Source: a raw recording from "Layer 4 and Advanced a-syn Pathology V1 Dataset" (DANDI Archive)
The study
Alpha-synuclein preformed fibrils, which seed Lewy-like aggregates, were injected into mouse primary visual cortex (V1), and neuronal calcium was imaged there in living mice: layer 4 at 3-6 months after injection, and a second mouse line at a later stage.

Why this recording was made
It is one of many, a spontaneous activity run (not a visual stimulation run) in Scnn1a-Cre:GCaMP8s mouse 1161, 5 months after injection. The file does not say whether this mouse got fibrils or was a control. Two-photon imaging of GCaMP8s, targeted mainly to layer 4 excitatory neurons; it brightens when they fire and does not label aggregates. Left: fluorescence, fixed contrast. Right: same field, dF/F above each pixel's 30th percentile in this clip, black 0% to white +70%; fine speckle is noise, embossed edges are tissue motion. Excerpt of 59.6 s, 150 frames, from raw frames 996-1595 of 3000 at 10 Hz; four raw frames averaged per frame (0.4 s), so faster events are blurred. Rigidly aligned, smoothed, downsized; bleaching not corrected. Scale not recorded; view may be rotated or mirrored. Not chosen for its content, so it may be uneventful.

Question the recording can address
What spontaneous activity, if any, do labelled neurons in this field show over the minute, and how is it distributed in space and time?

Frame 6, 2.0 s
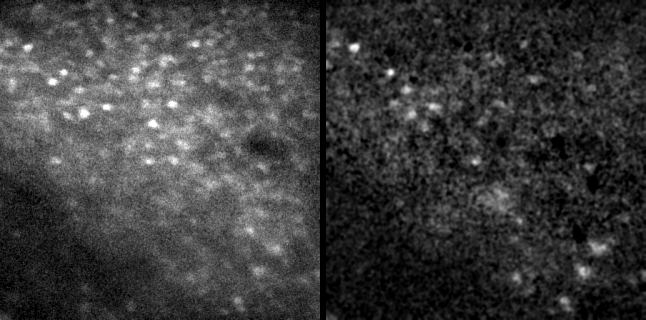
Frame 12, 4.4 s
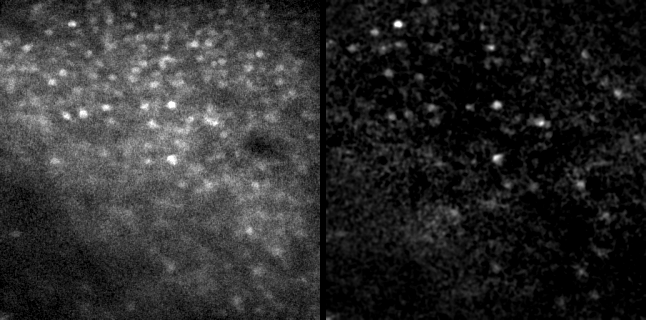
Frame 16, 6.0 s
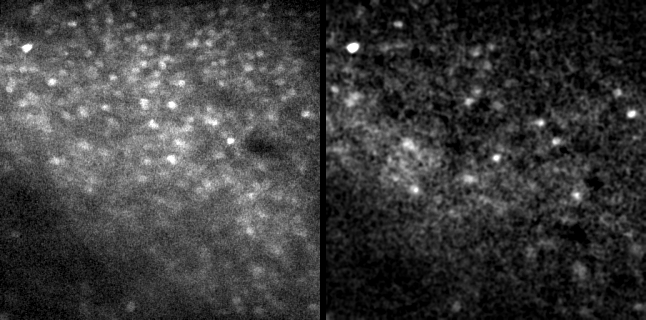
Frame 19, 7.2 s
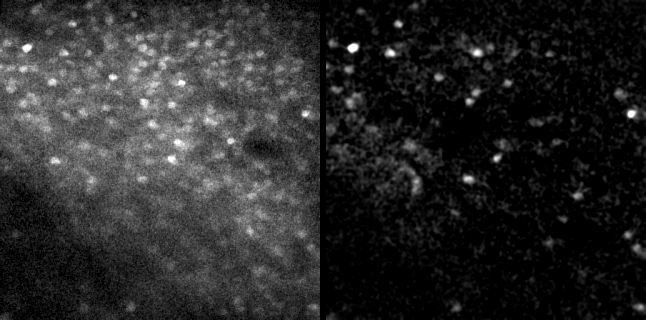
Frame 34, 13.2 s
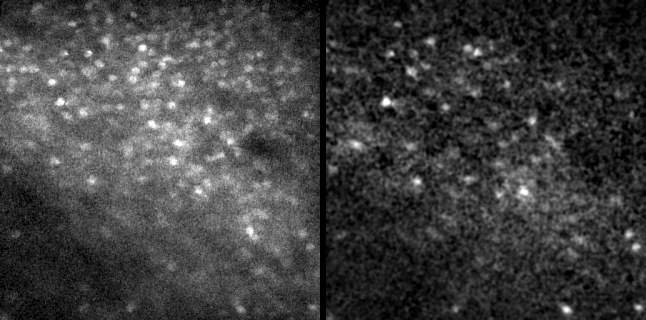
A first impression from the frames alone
Dark pits in early dF/F frames mark cells that later become persistently bright, so they may be silent switch cells and not movement. The notes read the dark pits at 1.6-2.0 and 6.0 s mostly as tissue movement. In the close-ups several pits fall on sites of later long-lasting activity: one at the vessel-side soma (raised from about 13 s), one at the cell beyond the vessel (on from 26 s). The wider view hints at another at the far-end soma that is conspicuous in raw fluorescence by 10-11.6 s and then stays bright to the end with only modest dF/F. A cell active for most of the clip raises its own 30th-percentile baseline, so its silence appears as a pit when surrounding haze rises. Inference: there may be a class of neurons with long on-states, partly hidden by this baseline. A slow tilt or focus drift on this side of the field is the main rival, though apparently different onset times argue against one single step.

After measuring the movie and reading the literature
Dark pits mark cells quieter than usual
Three dark spots early in the processed movie sit on nerve cells that were still quiet and later stayed bright for 20-28 seconds, but nearly every cell shows such a spot at some time, because the spots come largely from how resting brightness was computed.

What cannot be tested comes first: there is no z-reference stack, no full 3,000-frame trace and no record of spikes, behaviour or injection. Focus drift can be made unlikely, not excluded, and no disease claim is possible.

A neuron that is active for much of a clip can look like a hole when it is quiet. At three of three named sites (vessel-side soma, cell beyond the vessel, far-end soma), early pits coincide with cells that later stay bright for 21, 28 and 20 s, the three longest runs among 106 good-signal sites.

The general claim is weaker. A pit appears at some time on 98 of 106 sites, and only 5 of 9 distinct pit sites in the four key frames have a run of 10 s or more. Repeated early pits are more telling: 9 of 18 such sites later have a run of 10 s or more, against 2 of 88 others. That relation held in two of five other movies and failed or was untestable in three.

The mechanism at the named cells is largely the display baseline. It lies 8-41% above each cell's early level but not above the surround's, and the vessel-side pit returns whenever that cell pauses. Other baselines bring the three somata to about zero or above, but across all sites somata usually remain darker than their surround, as expected if haze rises around a silent cell. Because an early baseline would also cancel slow drift, that test alone is not decisive.

Motion is small. Against drift, neighbours do not rise together, onsets are 5.6, 10-11 and 26 s, and the vessel cell reverses. For drift, local structure changed unusually at the far-end onset, and the beyond and far cells share slow changes.

Corrections: the vessel-side cell turns on at 5.6 s, not 13 s, and the cells fluctuate; only the cell beyond the vessel is clearly two-state.

Processing matters. The pits come from a 30th percentile over a 60-s excerpt, with smoothing and a floor at zero. The brightening is not made that way, since it is visible in the fluorescence panel, but four-frame averaging hides separate bursts, display clipping flattens plateaus and the excerpt cuts runs off.

A class of switch cells is not supported: runs of 20 s or more occur at 6 of 776 sites over six movies, as the tail of a continuous distribution. Sustained firing is inferred from sub-second indicator decay. The nearest paper opened, PMC7815594, already describes negative deviations when tonically active cells pause; slow single-neuron rate changes are also known. What is left is this instance and a practical caution about short-clip baselines.

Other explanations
1. Lateral motion: 0.03. Largest per-frame residual in y or x 0.57 px, with a successful shift control; local block shifts under 0.27 px; no consistent bright partner edge, although one vessel quadrant in frame 6 was bright (12.8 vs ring 10.7).
2. Focus drift or tilt: 0.08 as main cause. For: at the far-end onset the before/after match of inactive local structure was the lowest in the clip (0.876; 5th percentile 0.897) and local contrast rose 8.0 to 8.9; the vessel onset was also low (8th percentile of times) and the beyond onset at the 16th. Beyond and far traces share slow level changes (r=0.72). Against: neighbours within 55 px step by a median -0.3 to +0.5 noise SD, with 0-1 rising (typical 1), though 3 fell at the vessel onset (typical 1); frame differences of beyond and far correlate 0.06; onsets are 5.6, 10-11 and 26 s and the vessel cell reverses. No z reference exists, so the decisive test cannot be run.
3. Distinct switch-cell class: 0.06. Two-state fit strong only in the beyond cell (delta BIC 63; vessel 9, far2 8, far 0.5).
4. Fibril effect: untestable, group unknown.
5. Chance: unlikely for the three named cells; quite possible for single pits elsewhere (98 of 106 sites have one).

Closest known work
PMC7815594 (opened as passages), nearest: same - tonic firing is absorbed into a high baseline, so pauses read as negative deviations. Differs - zebrafish and simulated data, no percentile pits in an image. What is left as new is only this instance: three V1 cells in one clip.
PMC8032960 (opened as passages): same - F0 choice changes apparent events. Differs - event statistics.
PMC6458908 (opened as passages): same - single neurons in awake mouse cortex vary over tens of seconds, largely with arousal. Differs - silicon probes in frontal cortex, no on/off class in the passages read.
PMC8643497 (opened as passages): same - two-photon calcium after fibril seeding, raised spontaneous activity. Differs - S1 layer 2/3, striatal seeding, 9 months; transient kinetics unchanged; slow fluctuations removed with an 8th percentile over 1,000 frames.
PMC8651654 (opened as a passage): Alzheimer model; F0 meant for both highly and rarely active cells.
PMC10060165 (opened as passages): indicator kinetics only.

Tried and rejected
First shift script failed on a library argument, replaced with a positive control. First pit script stopped after the main movie, rerun in a check. Pit counts do not follow mean image brightness (r=0.05). Early-pit sites rise later more often (83% vs 44% in main), but that is partly circular. Late pits on earlier-active cells occur in all six movies, so pits are not special to clip starts. My earlier claim that another baseline removes the pits was too broad; a check shows it holds for the three named cells' negative values in the tested frames (vessel nearly so), not for all sites or for relative darkness. Tests that could not be run: the full 3,000-frame trace, a z-stack, spikes or behaviour. Recomputed dF/F matches the shown panel at r=0.90 because the left panel is clipped 8-bit.

